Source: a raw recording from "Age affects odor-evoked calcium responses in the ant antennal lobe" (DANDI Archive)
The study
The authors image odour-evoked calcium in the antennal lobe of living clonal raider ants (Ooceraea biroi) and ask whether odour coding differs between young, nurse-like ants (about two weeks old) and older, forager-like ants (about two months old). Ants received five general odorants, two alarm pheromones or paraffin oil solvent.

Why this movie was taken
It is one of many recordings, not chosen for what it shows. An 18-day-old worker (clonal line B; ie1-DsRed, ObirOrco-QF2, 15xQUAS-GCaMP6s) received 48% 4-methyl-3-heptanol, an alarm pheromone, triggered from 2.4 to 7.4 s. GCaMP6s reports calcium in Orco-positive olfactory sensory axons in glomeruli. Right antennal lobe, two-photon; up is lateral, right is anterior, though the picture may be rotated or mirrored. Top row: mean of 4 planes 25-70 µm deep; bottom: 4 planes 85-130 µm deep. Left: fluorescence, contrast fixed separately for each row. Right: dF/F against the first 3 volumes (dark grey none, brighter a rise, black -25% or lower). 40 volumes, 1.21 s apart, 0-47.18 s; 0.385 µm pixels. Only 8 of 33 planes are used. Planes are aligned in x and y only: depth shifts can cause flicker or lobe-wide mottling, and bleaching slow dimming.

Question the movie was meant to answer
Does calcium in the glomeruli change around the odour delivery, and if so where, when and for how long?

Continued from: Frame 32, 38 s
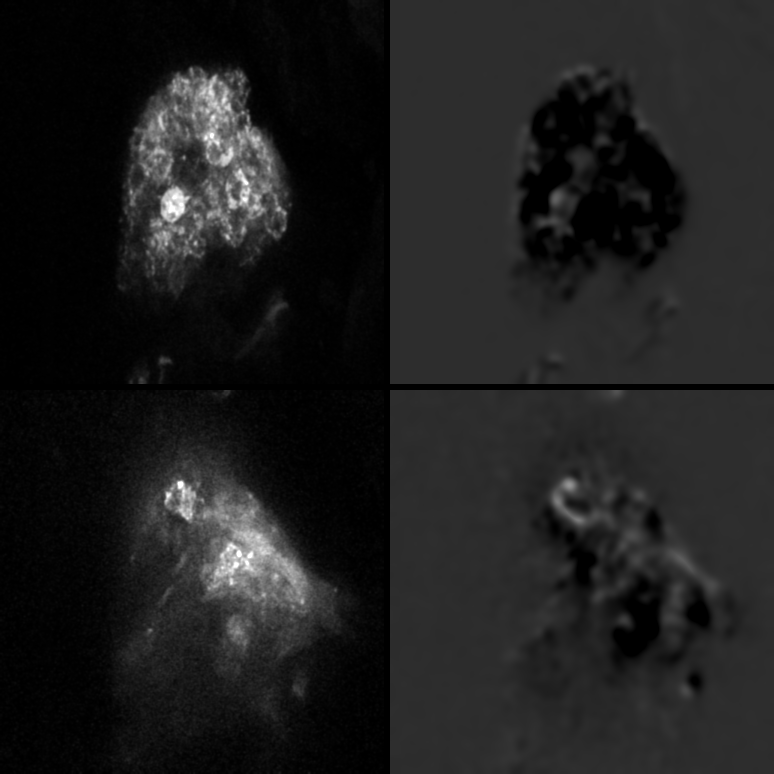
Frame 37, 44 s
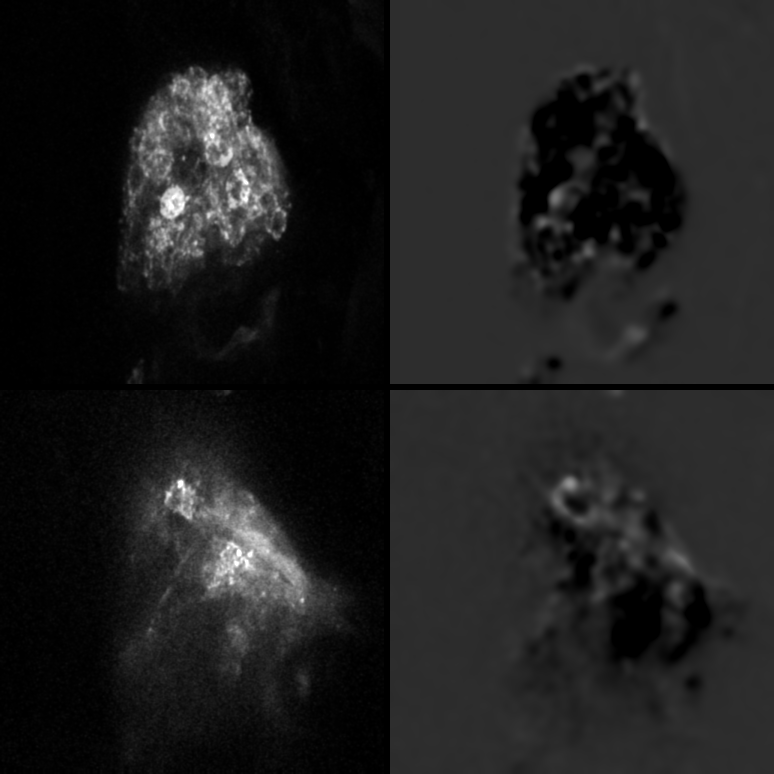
The brain is probably still rocking between positions, with no new odour response 31 to 36 s after the trigger ended. The fibre-like structure medial to the lobe takes its bent form at 40 s, straightens at 41 and 42 s, and bends again at 44 s. With each bend, the dimmed deep medial patch fills in and spreads, and with each straightening a notch of less-dimmed tissue returns. GCaMP6s kinetics in one group of axons would not reshape a structure outside the lobe in step, so tissue swinging through focus explains both better. Similar spacing between bends at 27 and 31 s hints at rhythmic pumping or muscle contraction, but sampling once per volume cannot give its true rate.

The ring around the deep lateral cluster is weak at the first bend yet strong at the second, so this rocking alone does not set its brightness. Slower drift or uneven deformation probably adds to it; persistent calcium is not excluded, but there is still no decay tied to the odour.

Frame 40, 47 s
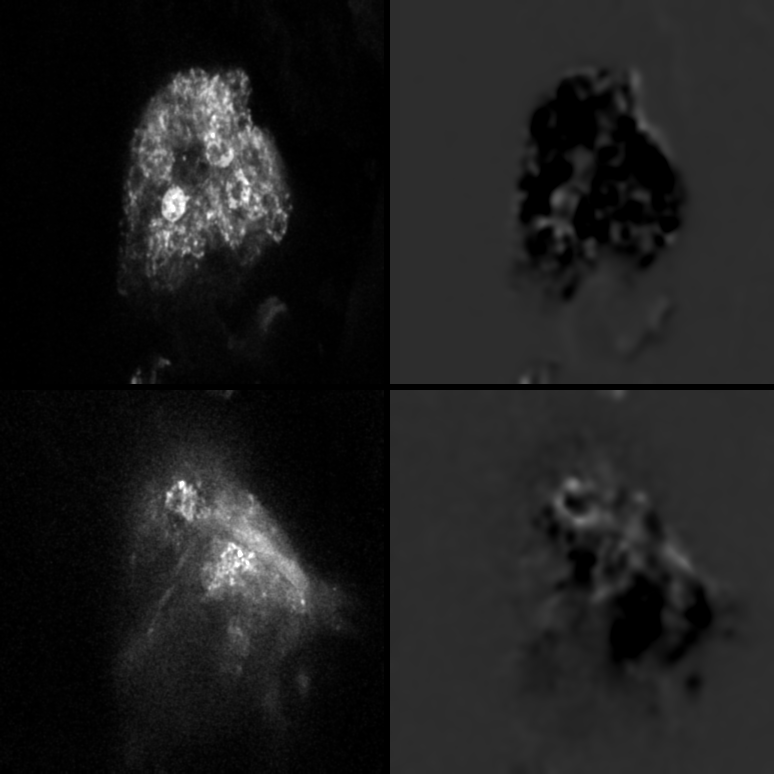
The recording ends with the anteromedial glomerulus at baseline and the brain probably still rocking, almost 40 s after the trigger ended. At 45 s the brain returns to the position in which this glomerulus had shown its pheromone response, yet the site is only about 2% above baseline, which supports a finished transient rather than a lasting shift.

At 45 s the dimmed deep medial patch also breaks up, a partial rim of raised signal returns along the central cluster, and the small anteromedial spot regains its paired rise and dip. By 47 s the patch has filled in again and the rim has faded, too quickly for GCaMP6s decay after strong firing. The fibre-like structure medial to the lobe meanwhile shrinks to a compact form instead of bending, so it and the patch do not always change in the same way; the lobe probably deforms unevenly.

The ring around the lateral cluster persists, weaker than at 15 s but never gone, its centre still unraised; displacement explains it better than calcium. The superficial lobe ends about 24% dimmer and the deep lobe about 10%, fitting lasting drift with bleaching, though inhibition is not excluded. Weak input, or glomeruli in the unseen planes, could also have responded.

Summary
Olfactory sensory neurons carry odour information from the antenna to glomeruli, where calcium entering their terminals drives transmitter release; GCaMP6s reports that input. At rest (0 s), terminals already outline rings and bright clusters, reflecting some mix of expression, axon density and resting calcium. The brain probably shifted before the trigger: the deep anterior margin dipped at 1 s and recovered at 2 s. During the trigger (2.4-7.4 s) no glomerulus clearly filled with signal; the margin dipped again at 4 s. A small anteromedial glomerulus in the deep planes then brightened by about 40% at 10 s and about 50% at 15 s, and faded to near baseline by about 31 s. A ring around the deep lateral cluster, faint at 2 s and clear from 6 s, fluctuated to 47 s. The superficial lobe dimmed by about 24% and the deep lobe by about 10%, unevenly, while terminal rings sharpened and faded. Repeated reversals, including bends of a fibre-like structure outside the lobe, suggest a brain rocking over slower depth drift, with some bleaching.

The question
Probably yes, in one glomerulus. The anteromedial deep glomerulus stayed within about 6% of baseline through 8 s, rose at 10 s, 7 s after trigger onset, and stayed raised, with swings from movement, until about 23 to 25 s. In matched brain positions its rise was about 5% at 4 s, 43% at 10 s, 51% at 15 s, 34% at 23 s, 21% at 25 s and 2% at 45 s, so position alone does not explain it. In a second recording from this ant the same pheromone lit a pair of glomeruli at the matching place, while ethylpyrazine did not light this site. Depth drift still limits certainty about size and exact timing. The lateral ring, visible before odour input could register, is more likely displacement. Lasting losses could hide weak responses or inhibition, and twenty-five planes are unseen.

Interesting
1. Only one small glomerulus gives a probable response to this alarm pheromone in these planes. A sparse code could let a few receptor types signal alarm; that function is a guess here. Its neighbour, the rounded structure just posterior, may belong to a responding pair but is obscured by movement. Test: repeat pheromone and solvent trials with all 33 planes and depth correction, then trace which receptor's axons fill it.

2. The fibre-like structure medial to the lobe repeatedly bends, at 13, 17, 22, 27, 31, 40 and 44 s, often 4 to 5 s apart. Muscle contraction, gut movement or haemolymph pumping might move it. Movement is likely; its source and true rhythm are guesses at this sampling rate. Test: fast single-plane imaging with a calcium-independent reference such as DsRed, while filming the mouthparts and body.

3. Terminals form hollow rings in some glomeruli, including the responding one at 10-15 s, while the brightest posterior glomerulus looks more filled. Sensory axons may occupy the rim and leave a core to other neurons, or optical sections may cut different levels. The rings are clear, their meaning uncertain. Test: label sensory axons and projection neurons in fixed brains, then reconstruct whole glomeruli.

